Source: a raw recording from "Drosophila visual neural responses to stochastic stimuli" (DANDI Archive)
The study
The authors altered ion channel expression in single cell types of the fruit fly's motion-detection circuit and asked how the timing of the inputs to T4 (light-edge) and T5 (dark-edge) cells sets the speed tuning of motion detection.

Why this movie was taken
It is one of many recordings collected to compare manipulated flies with controls. This living female fly is a genetic control, judging by its label (T4T5_GC6f_Mi4: Mi4 driver, no manipulation). T4 and T5 in the optic lobe carry GCaMP6f, which brightens as calcium rises; two-photon imaging, 930 nm excitation. Left panel: fluorescence, fixed contrast. Right panel: dF/F against each pixel's 25th percentile in this clip, from -37.5% (black) to +428.3% (white), dim pixels damped. The clip covers 0 to 59.69 s in 195 frames, each averaging 4 raw frames (raw 1-780 of 12762), at a stated 13 Hz (the series header says 3 Hz, taken as an error). Smoothed by 1 px, enlarged 2x; scale unknown, orientation possibly rotated or mirrored. Stored frames appear already motion-corrected, so black margins and jumps can occur; horizontal stripes or uniform flicker are probably stray stimulus light. The session used visual stimuli, but those shown during this clip are not stored.

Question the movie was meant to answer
How does T4 and T5 calcium vary in space and time during a visual-stimulus session in a control fly?

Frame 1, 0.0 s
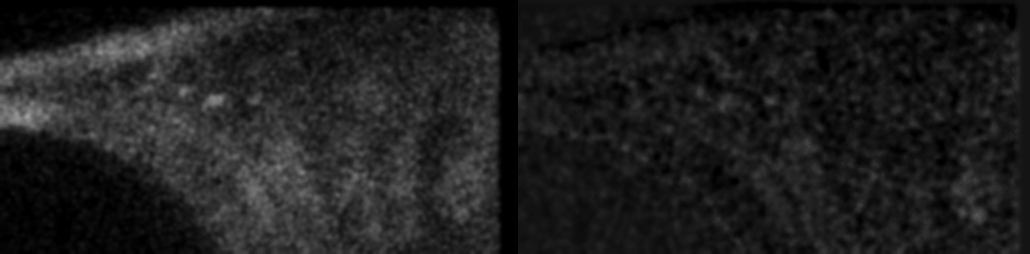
T4 and T5 cells are the fly's first strongly direction-selective neurons. In other work, T4 dendrites in the medulla compare light-edge inputs from neighbouring points in space, T5 dendrites in the lobula do the same for dark edges, and both send axons to four lobula plate layers, one per preferred direction (PMC5582866). Selectivity arises because the inputs differ in sign and timing. Mi4, which the driver in this fly targets but which is left unmanipulated, is a slow, GABAergic input to T4 but not a main input to T5 (PMC6338461, PMC7069908). Changing its kinetics could therefore shift speed tuning, and this control shows the intact circuit.

GCaMP6f fills a broad, faintly banded territory of interwoven processes, probably the lobula plate with its layered terminals. Two brighter strips converge at its narrow end. T4 dendrites lie in medulla layer 10 and T5 dendrites in lobula layer 1, on opposing faces of the two neuropils (PMC6338461). So the outer, bordering strip is probably T4 dendrites, and the strip beside the rounded unlabelled region is probably T5 dendrites, with deeper lobula inside. Compact spots between them may be bundled neurites. Layout alone doesn't prove this. Resting brightness reflects indicator density as well as calcium.

The population is quiet now. dF/F stays near baseline, with grain that looks like photon noise and only a slight elevation in a patch near one edge of the neuropil. Either no effective motion is reaching these receptive fields, or any response is too small to resolve here.

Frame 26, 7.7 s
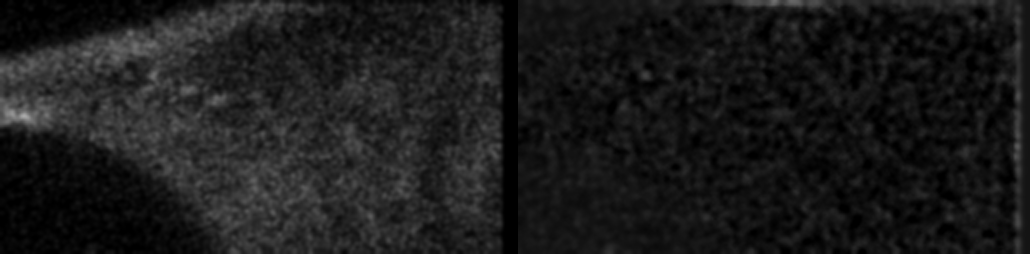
T4 and T5 settle to a low, even calcium level and stay there. Before settling, the broad neuropil and both strips brighten together, peaking about 40% above rest at 0.3–0.6 s and fading by about 2 s. Because fluorescence rises before it falls, bleaching alone can't explain this. Brief activity as the recording or display began would fit, with calcium then pumped out and buffered, but so diffuse a change could also be a small focus shift.

No group of terminals brightens afterward. The unlabelled region, which should show only stray screen light, also stays dark and steady, so the display was probably dark and unchanging. In other work T4 and T5 hardly respond even to full-field flashes (PMC13211874), so quiet terminals are expected when nothing moves. The compact spots between the strips flicker without a sustained rise. The bright dF/F lines along the field borders by 7.7 s come from sample shift and registration, not calcium.

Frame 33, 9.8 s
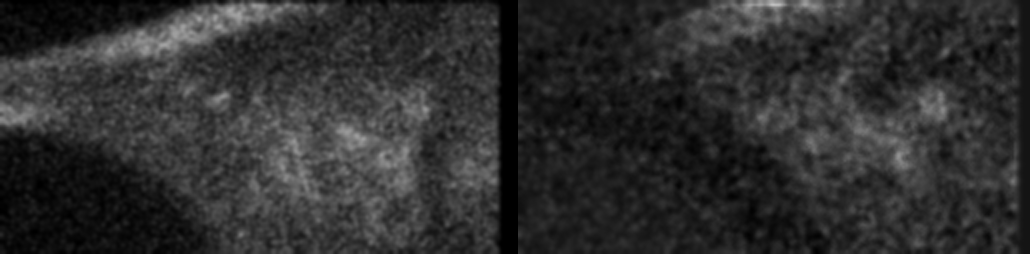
T4 and T5 processes switch from rest to a patterned calcium rise, the first clear local response in this clip, and it follows a change in the display. From about 8.6 s the unlabelled region and the dark tissue outside the labelled neuropil brighten together, as expected if stray light from a brightening screen reaches the detector. By 9.2 s a diagonal band in the broad neuropil has brightened, and over the next 0.6 s the rise strengthens and reaches farther from the narrow end, with compact hot spots by 9.8 s. A light edge entering the screen would brighten it gradually like this and recruit receptive fields in turn, so T4 is probably the main source. A uniform brightening is less likely to do so, since T4 and T5 hardly respond to full-field flashes in other work (PMC13211874).

The response is selective: the narrow end and the strip beside the unlabelled region stay near baseline once stray light is allowed for. The far end of the bordering strip roughly doubles in brightness while the tissue barely shifts, which fits calcium in T4 dendrites.

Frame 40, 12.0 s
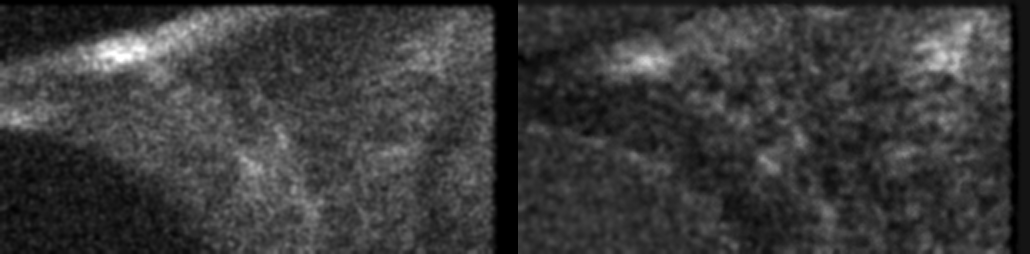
T4 and T5 calcium now rises in separate groups of processes in turn, rather than across the whole population, while the stray light keeps increasing. The hot spots in the broad neuropil peak near 10.5 s. The one nearest the field edge fades first, while its neighbour deeper in the neuropil lasts past 11.4 s. Alongside them, activity runs along the bordering strip toward the narrow end: its far part peaks near 10.2 s and the part nearer the narrow end near 11.4 s, about 180% above rest. This ordered recruitment fits a light edge crossing a retinotopic row of T4 dendrites. A thin curved band running from the strip through the neuropil peaks near 11.7 s and weakens by 12.0 s, and may carry T4 axons toward the lobula plate.

A new patch appears in the far corner by 11.7 s, before the larger sample shift at 12.0 s, so it is probably real calcium. Each group's decay over roughly a second fits drive ending, then calcium clearance and GCaMP6f unbinding. The strip beside the unlabelled region stays nearly silent, as T5 dendrites should if the edge is bright.

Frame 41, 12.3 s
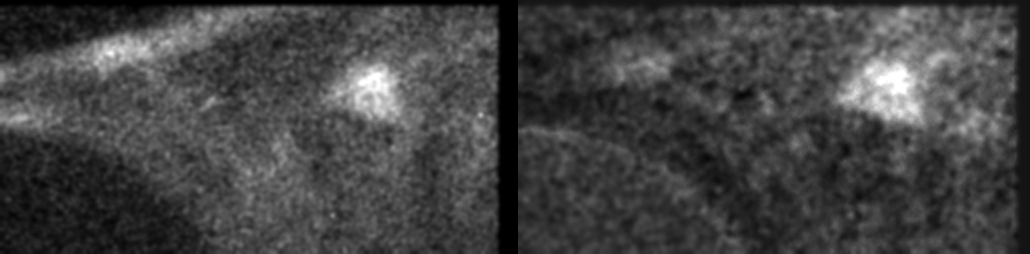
A group of T4/T5 processes in the broad neuropil fires up within about 0.3 s, as activity spreads inward from the far corner. Calcium there jumps from near baseline to around the top of the dF/F range, and raw fluorescence rises with it, so a low baseline alone doesn't explain it. Several bright lobes merge into one patch, as expected if neighbouring terminals are driven almost together. Its abrupt deep edge could mark a layer boundary or the limit of the receptive fields reached so far.

This onset is faster than the 9.2–9.8 s build-up, suggesting a brisk drive to many neighbouring terminals. The corner patch dims just as the new patch lights up beside it, and the bordering strip declines too. The sample has shifted slightly, visible as a thin dF/F rim along the unlabelled region, but hardly moves between 12.0 and 12.3 s, so displacement doesn't explain the spread. The stray light is still increasing, so a light edge reaching the next receptive fields along the lobula plate is the likeliest cause.

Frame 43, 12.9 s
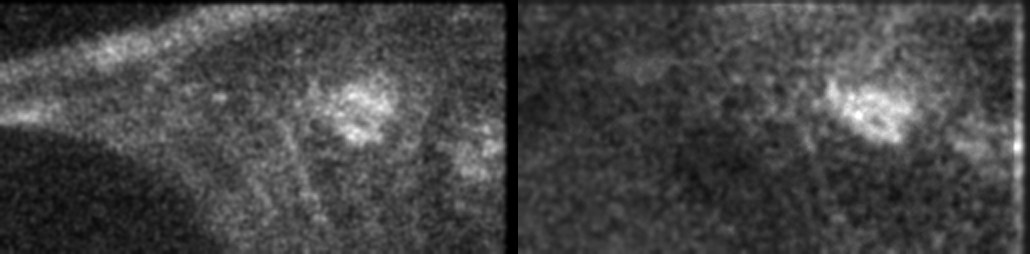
T4/T5 calcium peaks in the patch near 12.6 s, then begins to fall there while the active zone advances through the neuropil away from the bordering strip. Processes on the strip side weaken first as a band deeper in saturates the dF/F scale. By 12.9 s the response is dimmer and more mottled and has spread past its earlier deep edge. The bordering strip and the border of the unlabelled region move far less than the active zone, so lateral displacement doesn't explain this. The abrupt edge I suggested might be a layer boundary was probably just the front at that moment.

This sequence fits an edge sweeping across neighbouring receptive fields, each group of terminals brightening and then clearing calcium. The stray light is now nearly at its maximum, so the edge is probably bright and has crossed most of the screen. A small focus change may contribute to the mottling, since a thin neurite-like process also becomes visible nearby. A second group near the far margin brightens as well, and its rise survives allowance for stray light. The bordering strip continues to decay toward baseline.

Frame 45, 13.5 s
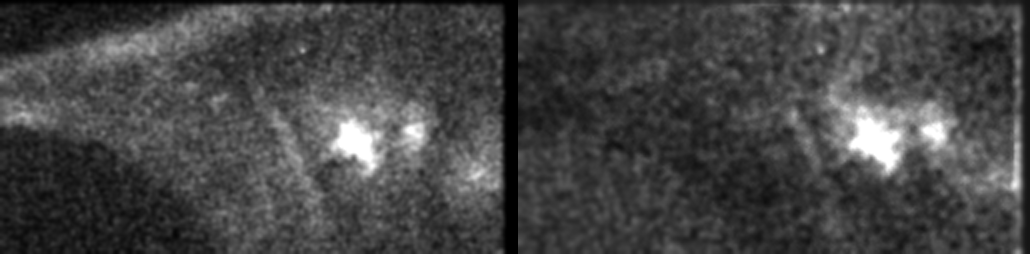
T4/T5 calcium strengthens again as the active front moves on, so the decline at 12.9 s was a shallow dip of under a fifth within one continuing sweep. The centre of activity shifts steadily deeper through 12.6, 12.9, 13.2 and 13.5 s, while the strip-side processes fall silent. By 13.2 s the deeper part saturates dF/F, and by 13.5 s raw fluorescence saturates across a compact, lobed core, probably a tight cluster of terminals. A neighbouring group toward the far margin rises diffusely by 13.2 s, then condenses into a bright spot. The margin group peaks at 13.2 s and partly fades, making its recruitment more credible.

A single bright edge passing successive terminals probably accounts for the whole sequence. A dark edge following it is unlikely, because the stray light stays at its bright plateau without dimming. Response delay and GCaMP6f kinetics, or an edge still crossing the last receptive fields, could explain strong calcium as the light levels off. The thin process brightens and shifts, suggesting movement or a focus change that may sharpen these clusters, but the ordered advance favours calcium.

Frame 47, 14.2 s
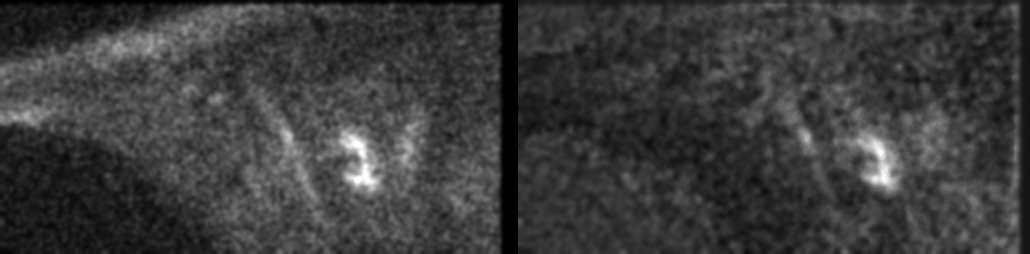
T4/T5 calcium falls quickly behind the advancing front, leaving only a few processes active. The compact core shrinks to a curved band by 13.8 s and to a thin, hooked process by 14.2 s, while the neighbouring group dims to a faint strand and the margin group drops to about a third of its peak. Drive has probably ended across most of these terminals, with calcium clearance and GCaMP6f unbinding setting the decay.

The loss is ordered: the side nearer the bordering strip goes dark first, while the hook's far end lights up just beyond the earlier core. The unlabelled region's border stays put, so this is probably the last step of the same sweep. The hook looks like one or a few branched axon terminals, fewer than the tight cluster I proposed. The stray light stays bright and steady, consistent with an edge that has finished crossing most of the screen.

The neurite-like process blurs, then sharpens and brightens by 14.2 s with a swelling along it. A focus change could explain this and also thin the hook, so calcium entry into that neurite remains tentative.

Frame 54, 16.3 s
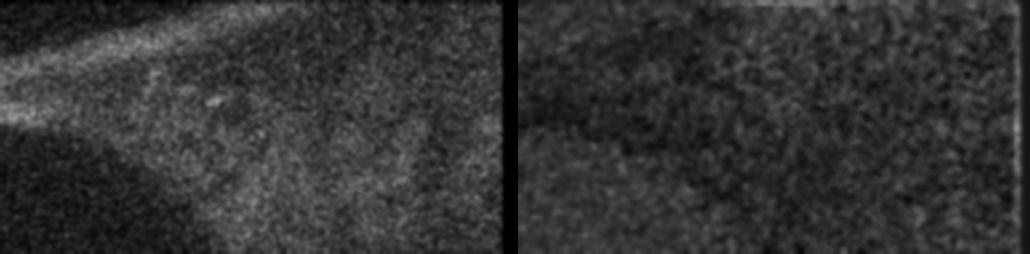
T4/T5 calcium returns to rest although the display remains bright, ending the sequence of local responses that began near 9.2 s. The last active terminals change from a hook to two lobes by 14.5 s, then lose most of their signal by 14.8 s. Weak spots linger near the far lobe at 15.4 s and a trace remains at 15.7 s, but by 16.0–16.3 s only grain is left. The steep fall and short tail fit loss of drive followed by calcium clearance and GCaMP6f unbinding, though a focus change could exaggerate the drop.

The unlabelled region holds its raised brightness throughout, so the slightly raised dF/F everywhere is mostly stray light rather than calcium. Silence under steady bright light is what motion detectors should show once the edge has passed.

The hook's change of shape weakens my reading of it as one or a few branched terminals, since different depths of a cluster could look this way. The neurite-like process blurs away by 14.5 s and only a fragment reappears briefly at 15.4 s, which favours movement through focus over a calcium event. No new group takes over.

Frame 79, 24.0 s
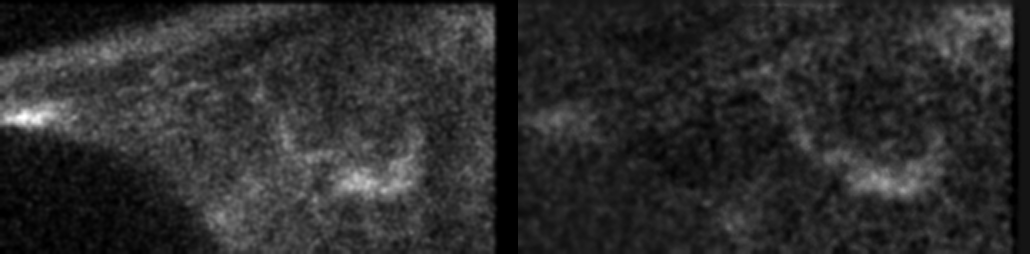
T4/T5 calcium stays near rest while the display is steadily bright, then rises again as it dims, probably with T5 now leading. Before the dimming, only small signals appear, such as a compact spot at 20.3 s. The unlabelled region starts to darken near 21 s. By 21.8–22.5 s a small streak in the neuropil and the deep end of the strip beside the unlabelled region brighten, the latter by about 80%. Between 22.8 and 24.0 s a curved band lights up through the broad neuropil, strongest in a lobed group of terminals at its deep end. At 24.0 s the narrow end of the same strip and a far-corner patch join in.

This time the bordering strip, which led during brightening, stays quiet. A dark edge crossing the screen would do exactly this, driving T5 dendrites in lobula layer 1 and T5 terminals in the lobula plate while leaving T4 dendrites in the medulla silent.

The sample shifts a little and compact spots between the strips fade, so focus may have changed. Such small motion wouldn't easily double the fluorescence of one strip and spare the other.

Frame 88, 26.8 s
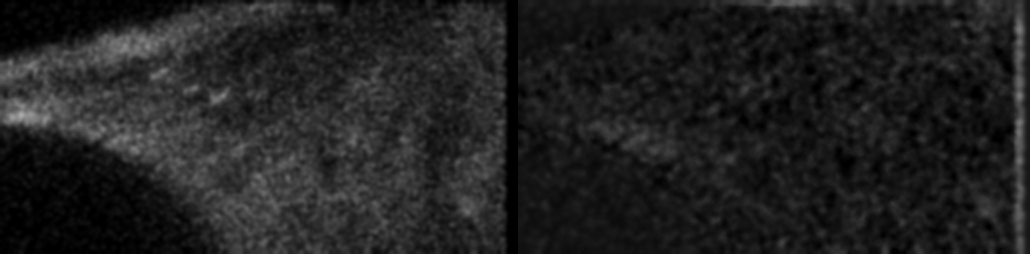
T4/T5 calcium sweeps through two structures at once before the population returns to rest. In the broad neuropil, the far-corner patch of 24.0 s moves inward through 24.3 and 24.6 s, becomes diffuse at 24.9–25.2 s, then condenses deeper as a compact patch at 25.8 s that is gone by 26.8 s. This runs the same way as the sweep near 12–14 s. Meanwhile a bright segment travels along the strip beside the unlabelled region, from the narrow end at 24.0 s to its middle by 24.9 s and its deeper part by 25.5 s. The curved band's deep lobe fades over the same interval.

The stray light falls throughout and reaches its dark floor near 26 s. A dark edge moving in the same direction as the earlier light edge would explain this: T5 dendrites light up in retinotopic order, and the same lobula plate layer is driven through T5 instead of T4. The stimulus itself isn't recorded, so this remains an inference.

Focus probably changes too. A thin, straight process appears at 24.6 s where the band's strip-side arm had been, so that arm may partly be a neurite. Part of the lobula-side strip stays mildly elevated after the patch has gone.

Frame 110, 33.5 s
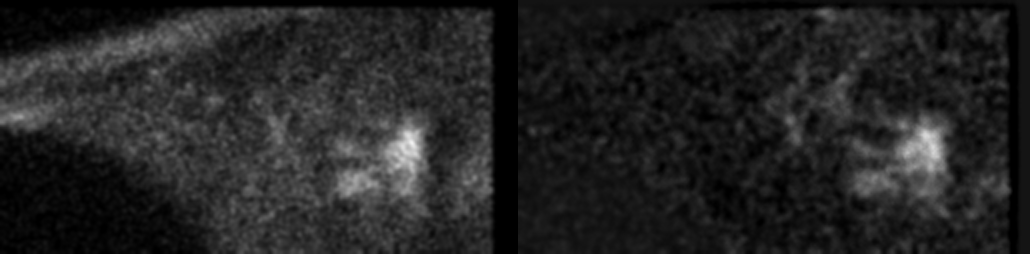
T4/T5 cells stay near rest in steady darkness for about six seconds, then a group of processes deep in the broad neuropil, toward the far margin, fires from 32.9 s. Raw fluorescence and dF/F rise together, and by 33.5 s there is a bright core with two weaker lobes on its strip side, probably clustered terminals. The active zone is already shifting toward the bordering strip as it grows. Fainter, branched processes nearer that strip rise only weakly, while the strip itself and the narrow end stay quiet. The unlabelled region has just begun to brighten, so a light edge is probably entering the receptive fields again.

During the dark period the strip beside the unlabelled region stays roughly 25–50% above rest until about 31.5 s. T5 calcium may be clearing slowly or being held up by the dark screen, but small tissue shifts along that border leave this uncertain.

Compact spots between the strips fade from 32.3 s as the sample shifts, much as at 24.0 s. The fly may be moving around the time of these responses. Focus could alter the patch's shape, but nothing comparably bright was there at rest, so calcium entry remains the better explanation.

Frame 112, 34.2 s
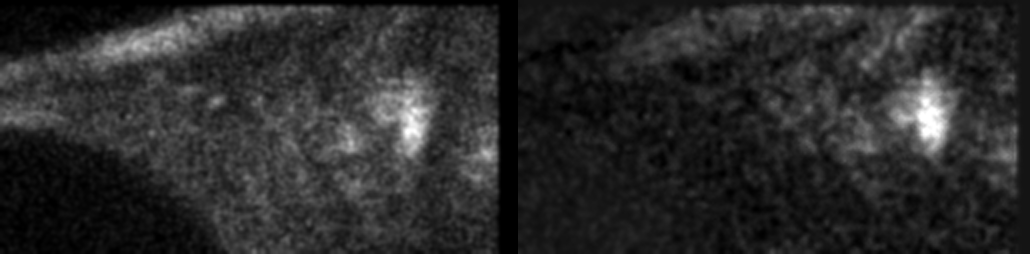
T4/T5 calcium climbs to a peak near 33.8 s while the active zone moves through the neuropil toward the bordering strip. The broad core condenses and saturates both raw fluorescence and dF/F, then by 34.2 s dims slightly and extends stripward. The lobe farthest from the strip fades first, and the far-margin group strengthens.

The compact spots between the strips and the border of the unlabelled region hardly move in that direction, so lateral tissue shift doesn't explain the advance. An edge crossing neighbouring receptive fields probably does. This progression runs opposite to the one at 12.3–14.2 s, yet the stray light is increasing in both, so a light edge has probably reversed direction. The core also sits mainly in a band beside the one that dominated then, as expected if opposite directions feed adjacent lobula plate layers.

By 34.2 s part of the bordering strip and faint strands beside it rise modestly, probably the first T4 dendrites of this strip to be reached. The spots sharpen again after fading, so changing focus may contribute to the core's peak.

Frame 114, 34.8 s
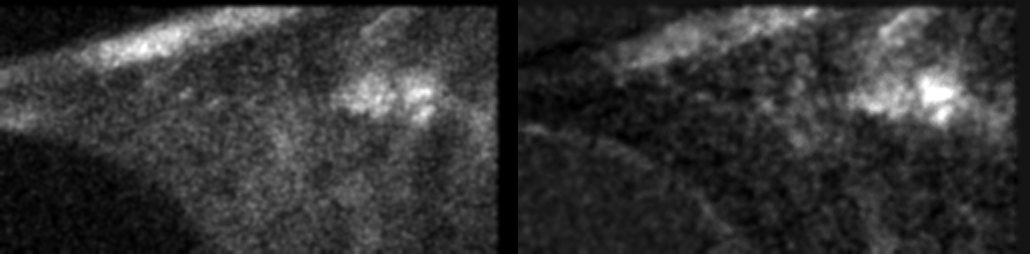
T4/T5 calcium keeps advancing toward the bordering strip and strengthens again as a neighbouring group is recruited. By 34.5 s the core has dimmed, most steeply at its deep end, while its stripward part stays active. By 34.8 s this part saturates dF/F again and splits into two lobes, and a cluster beside it, toward the narrow end, rises in both raw fluorescence and dF/F. The earlier deep lobe and the far-margin group fade. Loss behind the active zone and new activity ahead fit motion crossing successive receptive fields. The stray light rises steadily without dimming, so one light edge reaching another group of terminals explains the second rise better than a separate dark edge.

The bordering strip brightens along a longer stretch: its far part peaks at 34.5 s, nearly three times its resting level, while nearer parts are still rising. The unlabelled region's border shifts slightly and gains a dF/F rim, but that shift is far too small for such a gain. T4 dendrites in the medulla are probably being driven alongside T4 terminals in the lobula plate.

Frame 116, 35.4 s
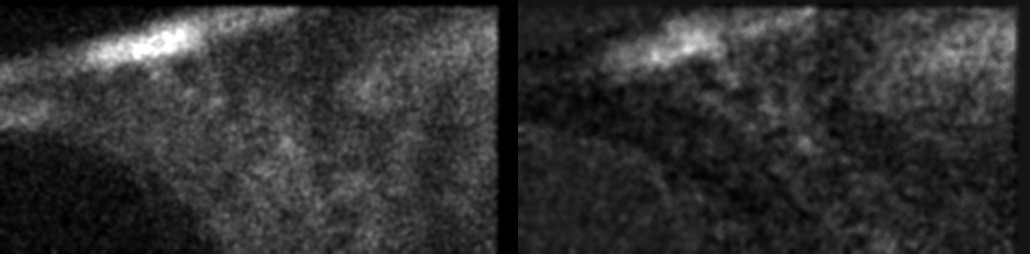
T4/T5 activity reaches the far corner of the broad neuropil as the sweep completes, and the bordering strip becomes the brightest part of the field. The deeper lobe, which saturated dF/F at 34.8 s, loses its compact form within 0.3 s. Its neighbour toward the narrow end lasts until 35.1 s, then is nearly gone by 35.4 s. A diffuse rise replaces them, centred closer to the corner in each frame. Because it continues the advance begun at 32.9 s, calcium in many terminals at the end of the path is likelier than blur from another depth, although so abrupt a loss of structure suggests that focus changed too.

The bordering strip's activity also travels. Its far part has passed its peak, the middle peaks at 35.1 s and the part nearer the narrow end at 35.4 s, with raw fluorescence saturated. The unlabelled region's border barely moves, so this is calcium rather than tissue shift. T4 dendrites in successive medulla columns are probably being crossed by the light edge. The strip beside the unlabelled region stays quiet, again separating a light response from a dark one.

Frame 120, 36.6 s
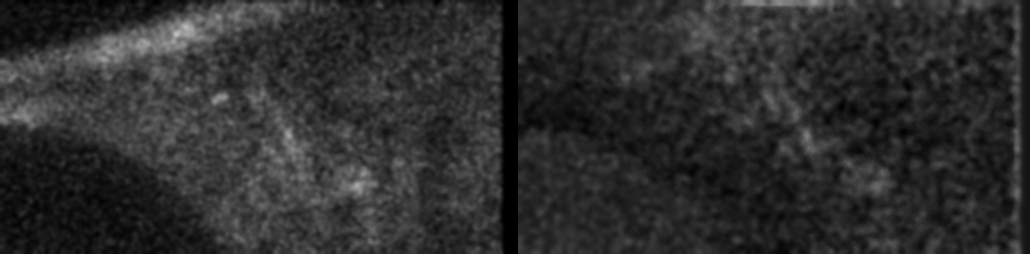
T4/T5 calcium subsides toward rest, with the bordering strip the last strongly active group. It is still bright at 35.7 s, then decays smoothly, leaving about a quarter of its peak by 36.6 s. A decay over about a second in a structure that keeps its outline fits loss of drive followed by calcium clearance and GCaMP6f unbinding.

The far-corner signal fades by about 36.0 s. As the end of the sweep through the neuropil, it probably lost its drive as the edge passed. The sample shifts slightly at the same time, so focus may exaggerate how fast it vanishes.

The stray light is still climbing, so the light edge has probably not finished crossing the screen although most receptive fields imaged here are already silent. That fits a retinotopic map in which this plane sees the edge early in its passage, whereas during the first brightening strong responses came late. A small deep cluster brightens at 36.3 s and is already dimming by 36.6 s, perhaps a few terminals responding weakly. A thin process beside it resembles the one at 24.6 s.

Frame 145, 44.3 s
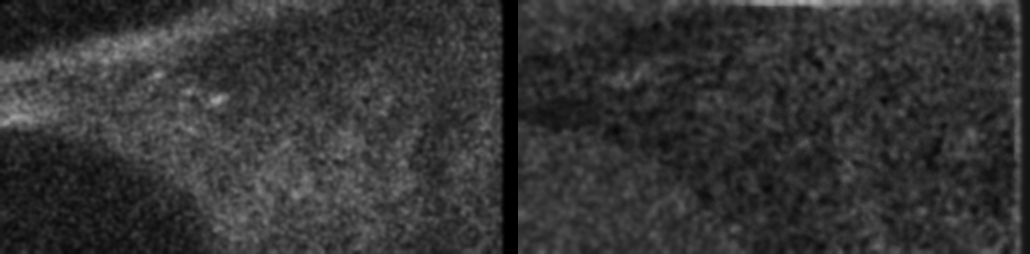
T4 and T5 give one more local response as the display finishes brightening, then rest. Between 36.9 and 37.8 s a strand in the neuropil, with a diffuse wedge joining it to the far part of the bordering strip, rises and peaks at 37.2 s at roughly 90% above rest, then fades by about 39.4 s. Neighbouring structures don't rise with it, so calcium in late-reached processes is likely, although the strand is a thin neurite that has come and gone with focus before. The small deep cluster is gone by 37.8 s.

The stray light levels off near 38 s and stays bright. Under this steady light, no group fires strongly at the moments sampled; a faint diffuse elevation near 39–40 s and weak deep spots near 40.6 and 42.5 s fade without developing. The uniformly raised dF/F is mostly stray light, and the thin rim along the unlabelled region at 43.1 s is sample shift.

The cells were equally quiet in steady darkness before 32.3 s. T4 and T5 are therefore responding to change crossing the screen rather than to its brightness.

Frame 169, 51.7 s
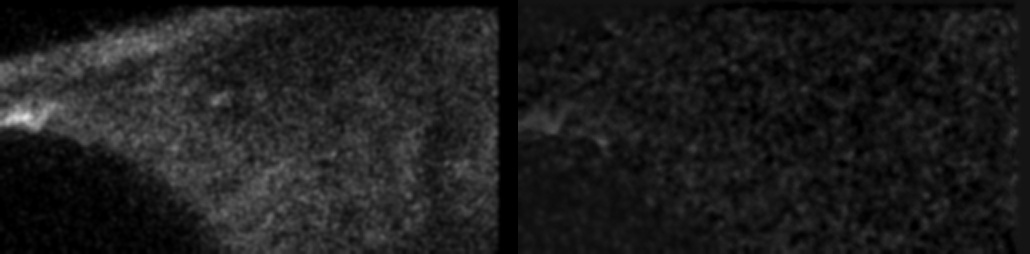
T4/T5 cells fire another bout as the display darkens, and activity sweeps through two structures in order. It begins at 45.2 s deep in the broad neuropil toward the far margin, then forms a lobed cluster that saturates dF/F at 45.5 s, moves through a diffuse arch with a thin strand at 46.5–46.8 s, and ends in the far corner at 47.4 s. Over the same period a patch travels along the strip beside the unlabelled region, from its deeper part at about 45.8 s to its middle at 46.8 s and the narrow end at 48.0 s, where raw fluorescence saturates. Both paths are the reverse of those at 24.0–25.8 s.

The unlabelled region dims from about 46 s to its dark floor near 50.5 s, while the bordering strip barely responds. A dark edge moving in the opposite direction to the previous dark edge would explain this, driving T5 dendrites column by column along lobula layer 1 and T5 terminals in the lobula plate. Calcium begins slightly before the dimming is measurable, so the stray light marks the edge only roughly.

The lobula-side strip then stays moderately elevated in the dark. Its jagged outline at 51.7 s suggests movement during scanning, making that residue uncertain.

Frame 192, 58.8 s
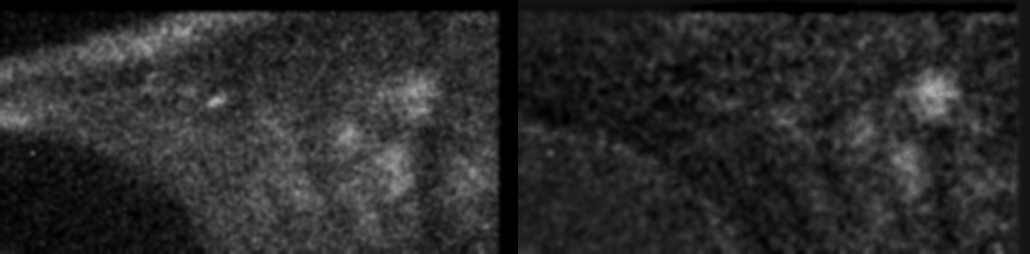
T4/T5 cells rest for several seconds in the dark, then several groups of processes in the broad neuropil become active as the display brightens again. The unlabelled region starts to brighten near 57 s and is about halfway to its earlier plateau by 58.8 s, so a light edge is probably crossing the screen and T4 is probably the main source. Weak, diffuse calcium appears first, at 57.8–58.5 s, in the two groups on the strip side and deeper in. The compact patch then jumps within about 0.6 s to become the strongest by 58.8 s, with a diffuse rise toward the far margin. Raw fluorescence and dF/F rise together and exceed the stray light, which favours calcium entry.

The bordering strip has risen only slightly by 58.8 s and the strip beside the unlabelled region stays quiet. The sample shifts and focus may change too, giving the rim along that border, but shift alone wouldn't easily create these patches.

The narrow end of the lobula-side strip loses its jagged outline by 52.9 s but stays raised until about 56.3 s, with fluctuations. T5 calcium may persist after a dark edge, although focus or position could contribute.

